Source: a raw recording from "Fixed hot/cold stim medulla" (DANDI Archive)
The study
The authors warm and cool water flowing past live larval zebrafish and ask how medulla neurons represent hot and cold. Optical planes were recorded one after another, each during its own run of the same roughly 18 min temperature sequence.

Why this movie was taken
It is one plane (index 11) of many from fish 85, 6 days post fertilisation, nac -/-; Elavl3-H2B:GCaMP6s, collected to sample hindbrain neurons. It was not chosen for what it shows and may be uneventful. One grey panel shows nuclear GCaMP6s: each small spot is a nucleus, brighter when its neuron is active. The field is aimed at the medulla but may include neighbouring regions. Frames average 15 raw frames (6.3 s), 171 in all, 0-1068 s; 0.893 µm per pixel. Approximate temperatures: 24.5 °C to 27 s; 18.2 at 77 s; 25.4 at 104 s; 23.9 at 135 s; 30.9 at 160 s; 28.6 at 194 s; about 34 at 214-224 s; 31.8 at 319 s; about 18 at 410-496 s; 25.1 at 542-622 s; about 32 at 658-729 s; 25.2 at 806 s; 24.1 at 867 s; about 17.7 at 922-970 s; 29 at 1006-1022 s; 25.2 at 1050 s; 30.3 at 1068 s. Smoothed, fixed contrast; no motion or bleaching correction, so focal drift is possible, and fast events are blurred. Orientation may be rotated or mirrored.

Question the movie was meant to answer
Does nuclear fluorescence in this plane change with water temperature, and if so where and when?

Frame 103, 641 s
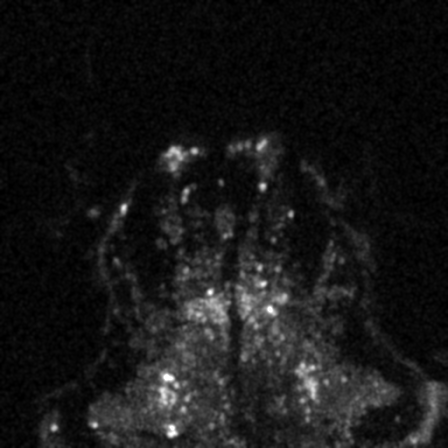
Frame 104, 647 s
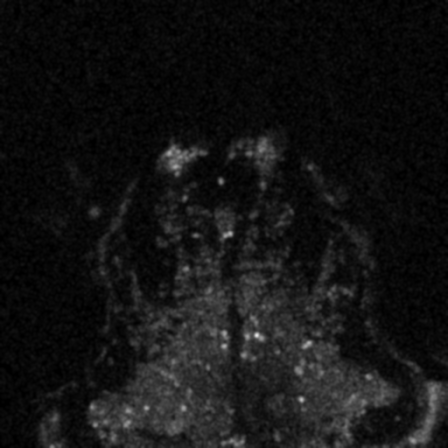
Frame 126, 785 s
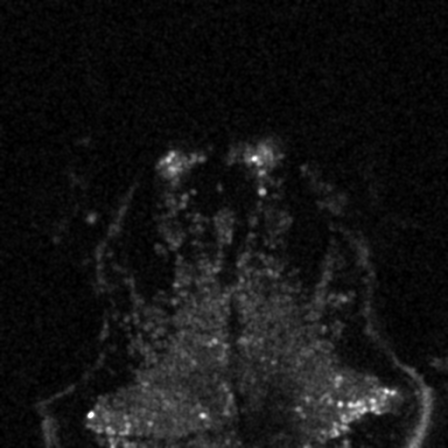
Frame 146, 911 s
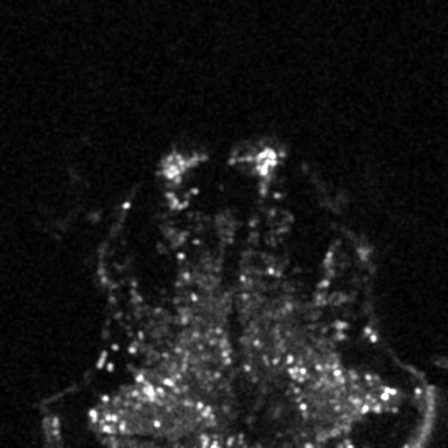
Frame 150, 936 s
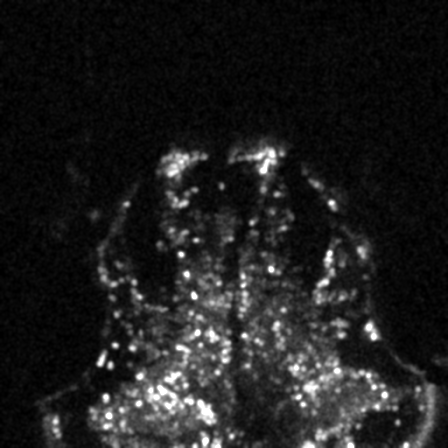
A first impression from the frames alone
Warm bursts may contain two populations: a compact band-plus-clusters trio, and scattered medial cells that follow. Seen: at 547 s (faint), 635 s and 999 s (intense) the band and lobe clusters light with few other medial nuclei. At 641 s individual bright nuclei are added around and beyond the band. At 647 and 666 s scattered cells nearer the lobes stand out while the band is weak or absent. At 214 s the scattered cells dominate, and at 1068 s both are present. The notes treat these mostly as one recurring response. Inference: the trio could be an early, warming-driven relay and the scattered cells a later integrating or premotor group. The 635-641-647 s order suits this, but tissue moved at 641-647 s and at 999 s, so different depths could also separate the patterns.

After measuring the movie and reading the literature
Two overlapping activity patterns, but no proven relay
In one plane of a young zebrafish's hindbrain, activity sometimes concentrates in a band with side clusters and sometimes in scattered cells, but the two groups overlap heavily, both also respond to cold, and the order in which they fire cannot be trusted.

What fails comes first. The proposal that a band-plus-clusters trio leads as a warming relay, with scattered cells following, is not supported. The trio leads in 1 of 5 warming episodes (635 s); in 3 of 5 both appear within the same 6.3 s frame, and in 1 (999 s) no scattered cells follow. The one leading case spans a depth change: quiet-tissue texture at 635 and 647 s agrees at only 0.50, against about 0.75 for good pairs. The trio is not a warming signal either: 4 of its 9 episodes fall outside warming, two in cold water. The scattered group fires in 10 of 42 hot frames but also in 19 cooler ones, 17 of them at about 20 °C or below.

My own first version was too strong. I had reported that the two patterns were uncorrelated (0.07), but those nuclei were chosen at activity peaks in the frames compared, which biases against correlation. With 373 nuclei taken from the median image, the 999 s burst correlates 0.38 with the later hot-plateau pattern. More cells than chance join both (18 against 5.1), and strictly scattered cells are few (3 or 12 of 373). The second plane I had counted as a repeat does not separate the groups (0.53 against 0.51). So 0 of 5 other movies confirm it.

What remains is a modest difference. At 999 s the band and lobes are very bright while the right medial area is at baseline, and 73% of the signal lies in boxes covering 13% of the area; at 653-672 s that share is 0.37-0.46. The scattered pattern repeats across two hot ramps at 0.72, clearly more than 0.38. Held-out frames support a difference in 8 of 17 cases.

Could processing produce it? Averaging 15 raw frames hides order and brief motion. Uncorrected drift of 4-5 pixels can exchange nuclei. Neighbours of the 999 s frame match the later frames' plane (0.71-0.73), but that frame itself less well (0.63-0.64), so a brief excursion is not excluded. One plane of one fish cannot show circuits.

Best reading, inferred: overlapping recruitment whose balance shifts with ramp, history or movement; one graded network is a serious rival. Similar dense bursts in fish 91 and plane 13, without clear warming, hint at movement or arousal, which is untested. The nearest opened paper, PMC10545542, maps motor subsets without temperature; little here is new beyond the layout.

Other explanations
1. One graded population sampled at different strengths (about 30%). For: overlap above chance (18 against 5.1; 8 against 1.9); 160 correlates 0.58-0.66 with 34, 103 and 171; plane 5 shows no separation. Against: strong 999 s burst leaves the right medial ROI at baseline; 0.72 vs 0.38.
2. Depth change (about 15%). For: 4-5 px drift follows ramps; texture 102 vs 104 is 0.50, 88 vs 105 is 0.46, 55 vs 106 is 0.61, so contrasts using 88, 102 or 55 are confounded. Against: frames 159 and 161 match 105/106 at 0.71-0.73. But 160 itself matches only 0.63-0.64, so a brief excursion during the burst stays possible; band signal falls to 0.03 within one frame.
3. Early warming relay then later integrator or premotor cells (about 5%). For: 635 s, 1 of 5 episodes. Against: 3 of 5 simultaneous, 1 of 5 with no follow-up, and depth changes across 635-647 s.
4. Different movements recruit different sets: overlaps with the best account; cannot be tested without tail recording.

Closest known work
PMC10545542 (opened, passages) is nearest: brainstem reticulospinal subsets encode different motor components, and stimulation evokes swims or struggles. Same: spatially distinct hindbrain groups. Differs: no temperature, defined V2a cells, tail recorded.
PMC12393609 (opened, passages): motor- and non-motor-associated neurons clustered brain-wide; no thermal ramp.
PMC10624821 (abstract only): fly ON transients that track temperature change. PMC8456632 (abstract only): temperature alters larval zebrafish locomotion.
Earlier zebrafish heat-imaging work is recalled from memory, not opened. What is left as new is small: the particular band-plus-lobes layout in one plane of one fish, with no proven role.

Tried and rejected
Independent populations (0.07): lost on activity-blind nuclei, 0.38. Plane 5 as a replicate: withdrawn, only 4 of 14 frames and no separation in a check. Hot threshold near 30 °C: withdrawn, 19 colder frames. Trio as warming-specific: 4 of 9 episodes are not warming. Trio-first order: 1 of 5. Frames 88, 102 and 55 as clean contrasts: depth differs. First quiet-tissue mask: removed 77% of tissue, redone. Not runnable: 2.4 Hz raw frames to resolve order or motion within 6.3 s, simultaneous depths, tail tracking. No duplicate frames; saturation about 0.05%.

